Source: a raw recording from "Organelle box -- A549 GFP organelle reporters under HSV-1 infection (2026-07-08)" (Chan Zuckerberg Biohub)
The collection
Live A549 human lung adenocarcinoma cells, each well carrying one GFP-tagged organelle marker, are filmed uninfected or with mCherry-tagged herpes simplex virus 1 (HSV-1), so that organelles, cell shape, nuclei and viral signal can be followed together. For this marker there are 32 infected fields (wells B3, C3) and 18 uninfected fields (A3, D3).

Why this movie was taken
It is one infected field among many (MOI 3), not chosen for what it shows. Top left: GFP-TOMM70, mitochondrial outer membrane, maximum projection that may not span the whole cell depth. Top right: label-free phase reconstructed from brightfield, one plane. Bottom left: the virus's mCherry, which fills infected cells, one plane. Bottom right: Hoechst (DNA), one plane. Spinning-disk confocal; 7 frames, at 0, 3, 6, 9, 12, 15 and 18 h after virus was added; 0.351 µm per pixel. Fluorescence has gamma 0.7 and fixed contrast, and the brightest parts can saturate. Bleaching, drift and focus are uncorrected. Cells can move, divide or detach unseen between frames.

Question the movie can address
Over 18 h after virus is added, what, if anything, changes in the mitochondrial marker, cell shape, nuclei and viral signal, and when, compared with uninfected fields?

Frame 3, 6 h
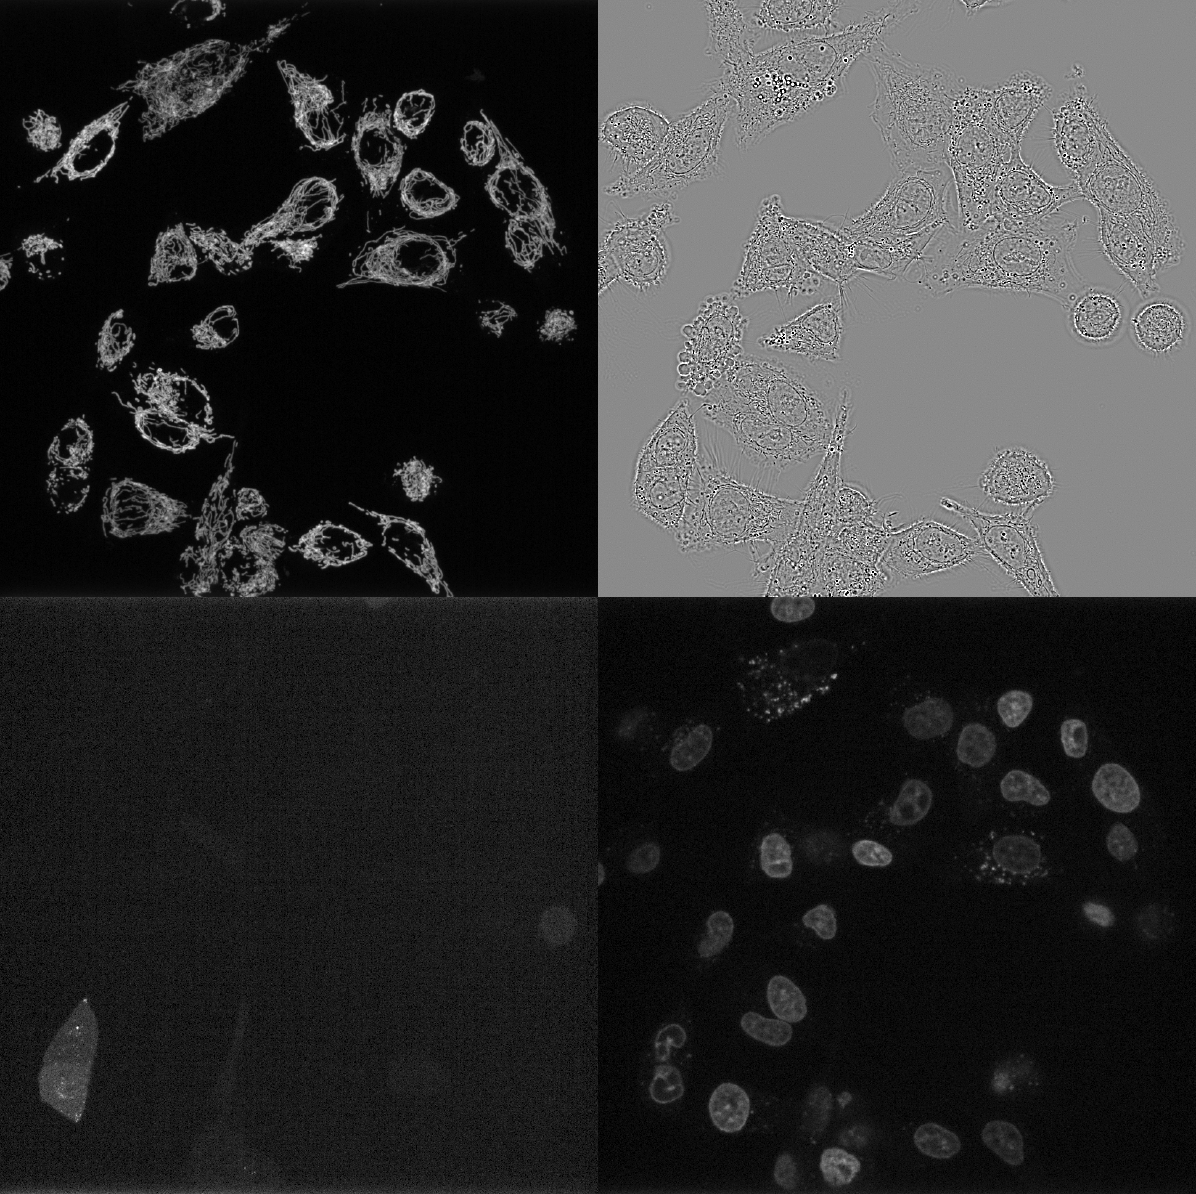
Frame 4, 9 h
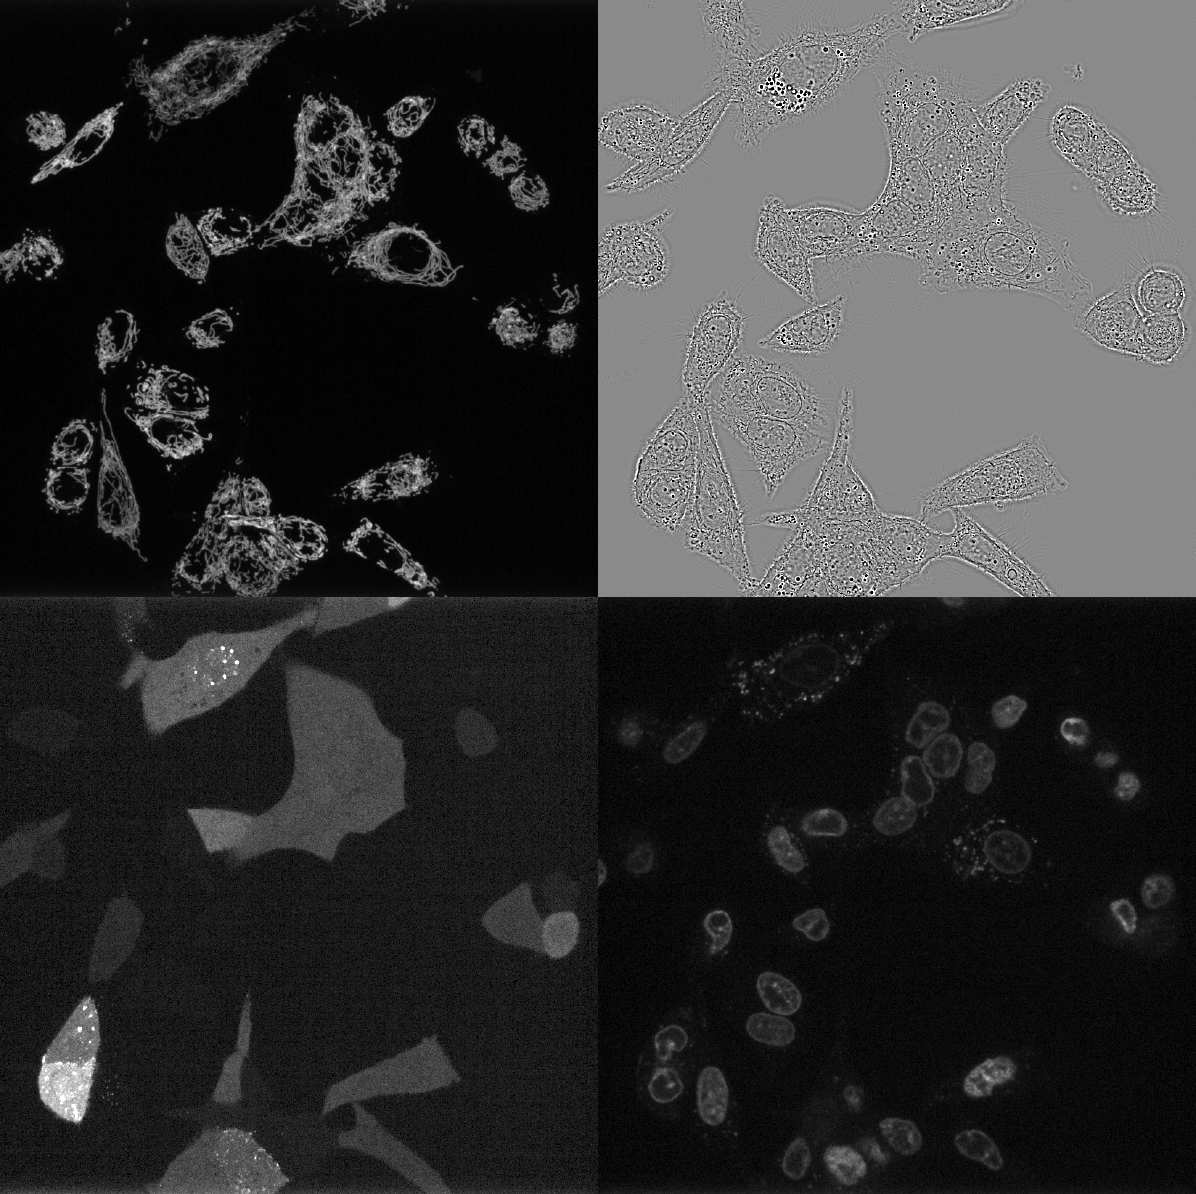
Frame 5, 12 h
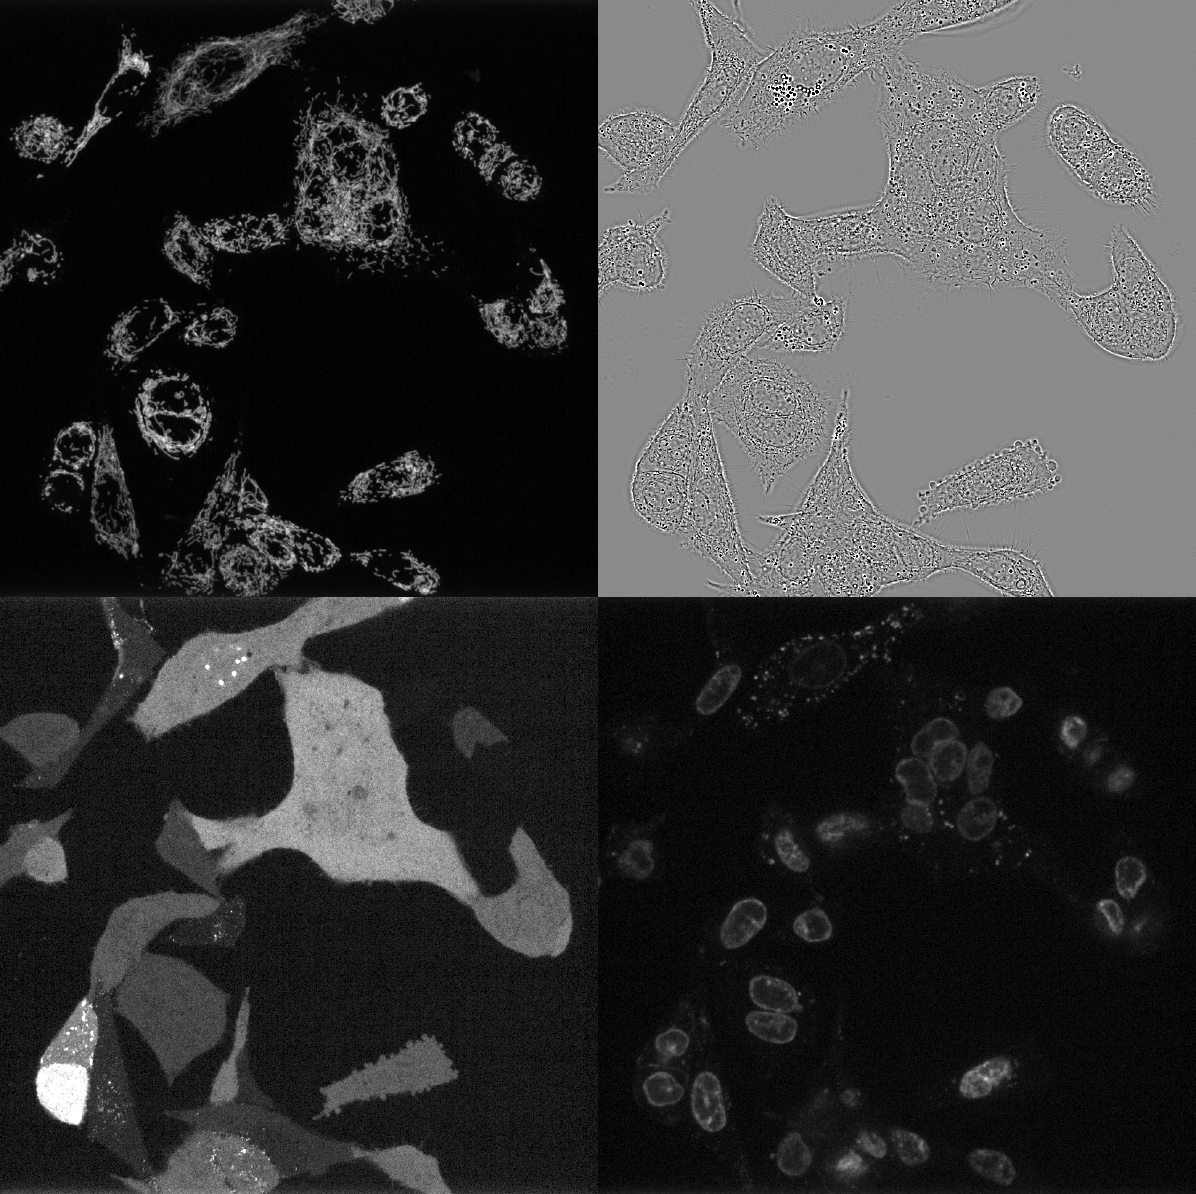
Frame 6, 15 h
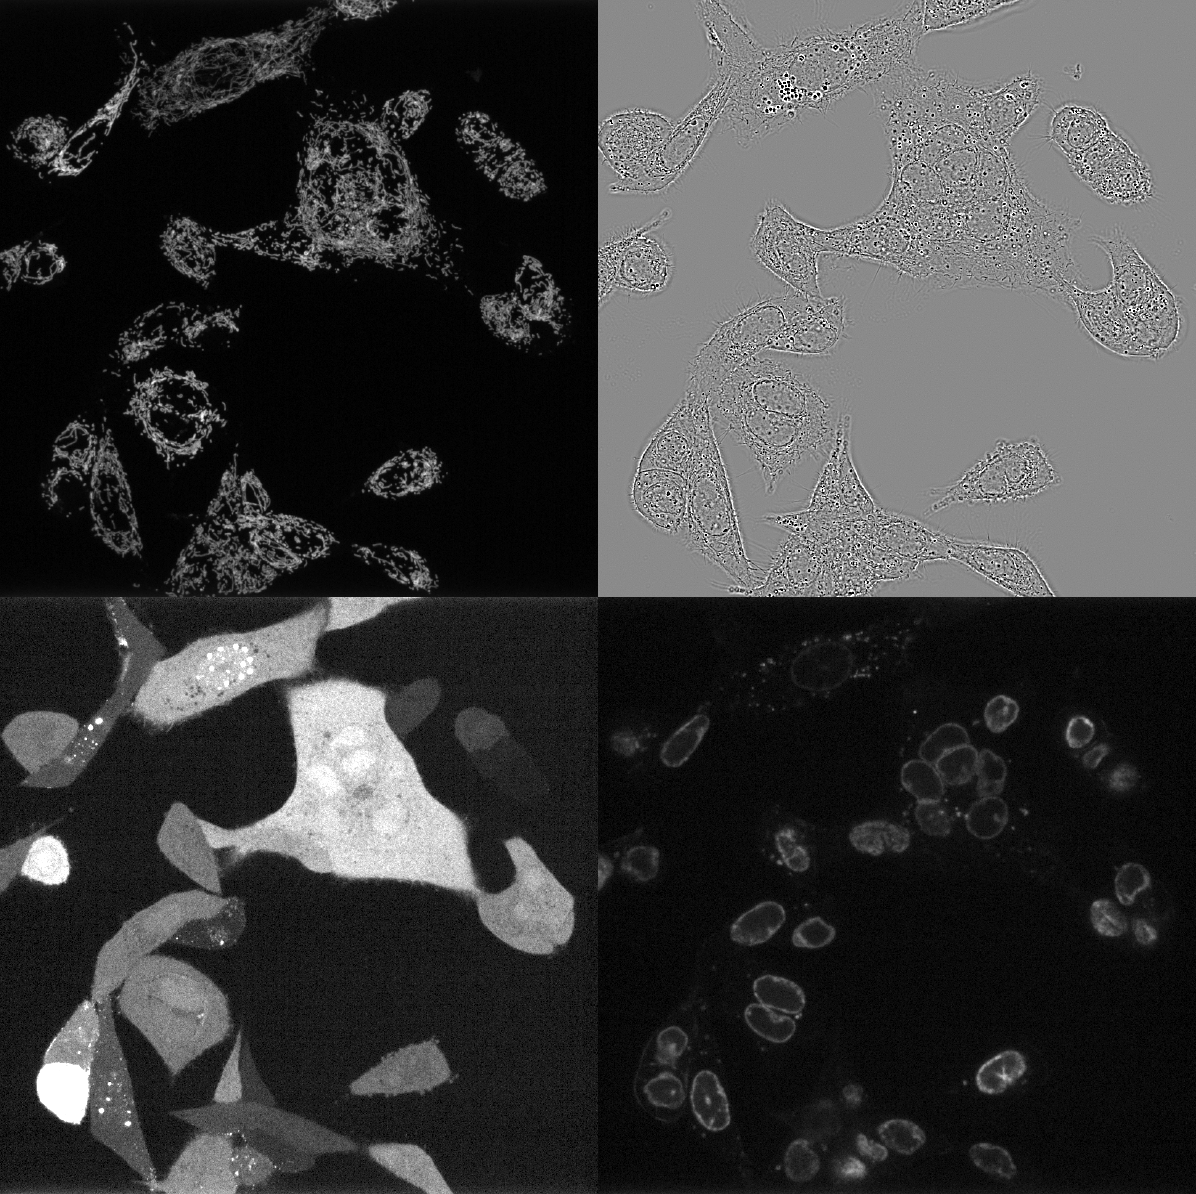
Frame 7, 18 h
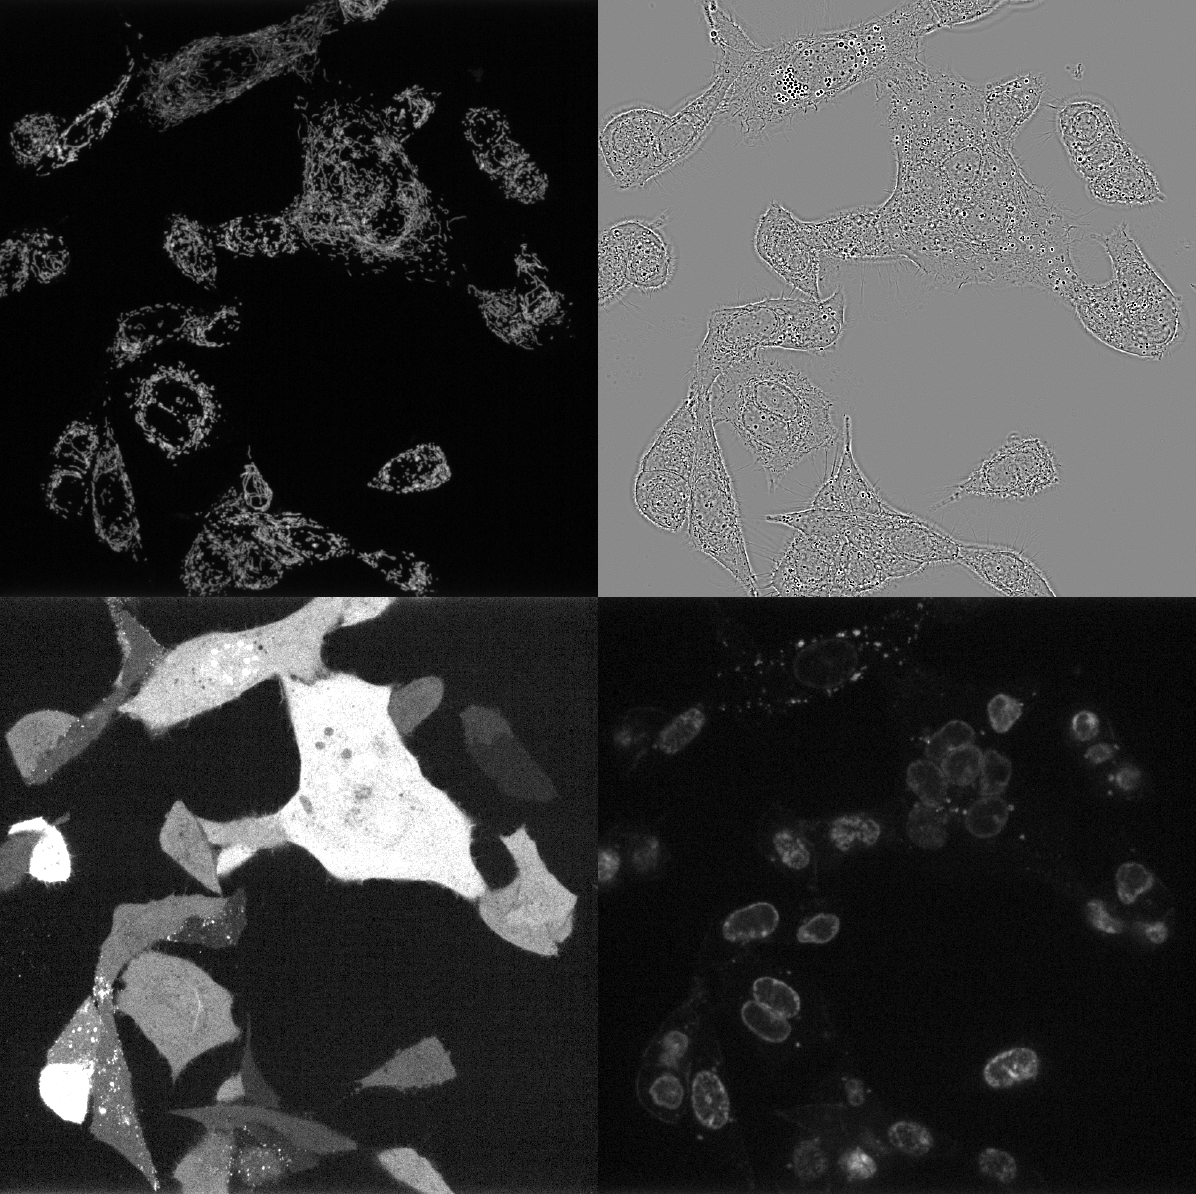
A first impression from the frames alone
MCherry puncta spread around the earliest, brightest expressor and build up in dimmer neighbours. Seen: from 6-9 h the dimmer half of the first-positive pair holds bright puncta. The adjoining spindle cell later gains puncta in its nucleus and cytoplasm, and by 18 h puncta crowd where these cells meet the arched cell. Their diffuse mCherry stays well below that of the brightest cell. Inference: packaged reporter or cell fragments may pass to neighbours without cytoplasmic mixing, through uptake, trogocytosis or vesicles. Each cell could instead be concentrating its own reporter by autophagy or in viral assemblies.

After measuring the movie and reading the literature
Viral specks appear over nuclei, later at edges
In herpes-infected lung cancer cells, the brightest specks of the viral red label lie mostly over nuclei at 9 hours and mostly at cell edges and contacts by 18 hours, which resembles known virus assembly and exit more than hand-over from a bright neighbour, though the movie cannot identify the specks.

The first reader saw bright mCherry puncta in dim cells beside the earliest, brightest expressor, and suggested either transfer between cells or concentration of each cell's own reporter, in autophagic bodies or viral assemblies. What the puncta are cannot be tested here: there is no capsid or lysosome label, no z-stack and no marked recipient.

The puncta are real. They appear in the dim half of the pair at 6-9 h, in the spindle cell from 9 h, and in a dense junction cluster at 18 h. Uninfected wells show none in 14 frames, and planted spots of 40 grey levels or more are all recovered.

In the spindle cell, 5/5 puncta at 9 h and 9/11 at 12 h overlie its own nucleus, about a third of the cell. Later the bias is not significant. Across four infected fields, 81/121 strong puncta are over nuclei at 9 h against 40 expected; by 18 h it is 145/494 against 141. Meanwhile the edge and contact share rises from 24% to 61%, though 15 h interrupts the trend.

Some results go against a simple nucleus-first story. Compared with a ring around each nucleus, strong puncta are denser inside in 11/14 nuclei at 9 h and 14/19 at 12 h, both just short of significance; only 15 h passes (27/38). Including weaker puncta removes the effect, and the strong-puncta split was chosen after a weaker first count. A few heavily loaded nuclei carry much of the pooled excess (inference).

The neighbour claim is mixed. At 12 h, 7/11 dim nuclei near a very bright cell are punctate against 15/73 farther off (p=0.006); this survives eroding the nuclei but not a higher brightness cutoff. At 9, 15 and 18 h there is no excess. Rank correlations change sign between 9 and 18 h. Transfer is therefore less likely, not excluded.

The best account is viral assembly and exit. HSV-1 with a tagged capsid is described in nuclei and then at cell contacts (PMC10883806; PMC11406995), and tagged VP26 can aggregate in nuclei (PMC3432071). The record does not name this virus's tagged protein. Single-plane images cannot place puncta inside nuclei, and three-hour gaps prevent following one punctum. Little is new beyond a warning that mCherry here is not only a diffuse cell filler.

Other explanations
1. Transfer of reporter packages from bright neighbours: about 10%. For: the 12 h near excess (7/11 vs 15/73, p=0.006; lost at the highest cutoff), the weak 18 h distance correlation, and the contact cluster touching both cells. Against: spindle puncta start over its nucleus; no near excess at 9, 15 or 18 h; 8/55 far nuclei are already punctate at 9 h. The near excess could also reflect locally shared infection timing or virions at contacts (inference). The decisive test, unlabelled non-permissive recipients, cannot be run here.
2. Autophagic/lysosomal concentration of own mCherry: about 10%. Against: strong puncta favour nuclei at 9 h; in the top punctate cell they do not match cytoplasmic Hoechst specks by eye. Not testable without a lysosome label.
3. Nuclear aggregates of tagged or free reporter without capsids as the whole story: about 8%. Does not explain edge accumulation, but may explain large blobs.
4. Noise, autofluorescence or display: about 2%; none in 14 uninfected frames.

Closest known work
Nearest: PMC10883806 (opened, passages): HSV-1 particles exit singly and accumulate over time at the cell periphery and cell-cell contacts, contributing to spread; productive cells are recognised by nuclear mRFP-VP26. Same: nuclear red signal, then contact clusters. Differs: known capsid tag, fast imaging, other cells in the passages read. Left as new: only the sight of such puncta in this A549 dataset, whose tag is unnamed.
PMC11406995 (opened, passages): mRFP-VP26 in nuclei and at corners, extensions and junctions by 6 hpi in Vero and MRC5 cells.
PMC3432071 (opened, passages): tagged VP26 can form nuclear aggregates, often without capsids; mRFP-VP26 least prone.
PMC2806835 (abstract only): trogocytosis transfers membrane-anchored proteins in lymphocytes; different cells and cargo.
PMC4822280 (abstract only): review of extracellular vesicles in HSV-1 infection; no match to nuclear puncta.

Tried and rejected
Autofluorescence or noise: rejected. Detector blindness: rejected for spots of 40 grey levels or more; faint ones are missed. Proximity to very bright cells: not rejected; significant at 12 h only and cutoff-dependent. Projection, averaging or excerpting: mCherry is a single slice, so a maximum projection did not make the puncta; size reduction, gamma and saturation change apparent size and contrast and can hide puncta in bright cells, and puncta above or below a nucleus could look nuclear. The uniform expectation in a check ignores cell thickness. A 15 h nuclear mask merged with neighbours and was replaced. The strong/edge split was chosen after the whole-field count showed no consistent enrichment, so it is exploratory.

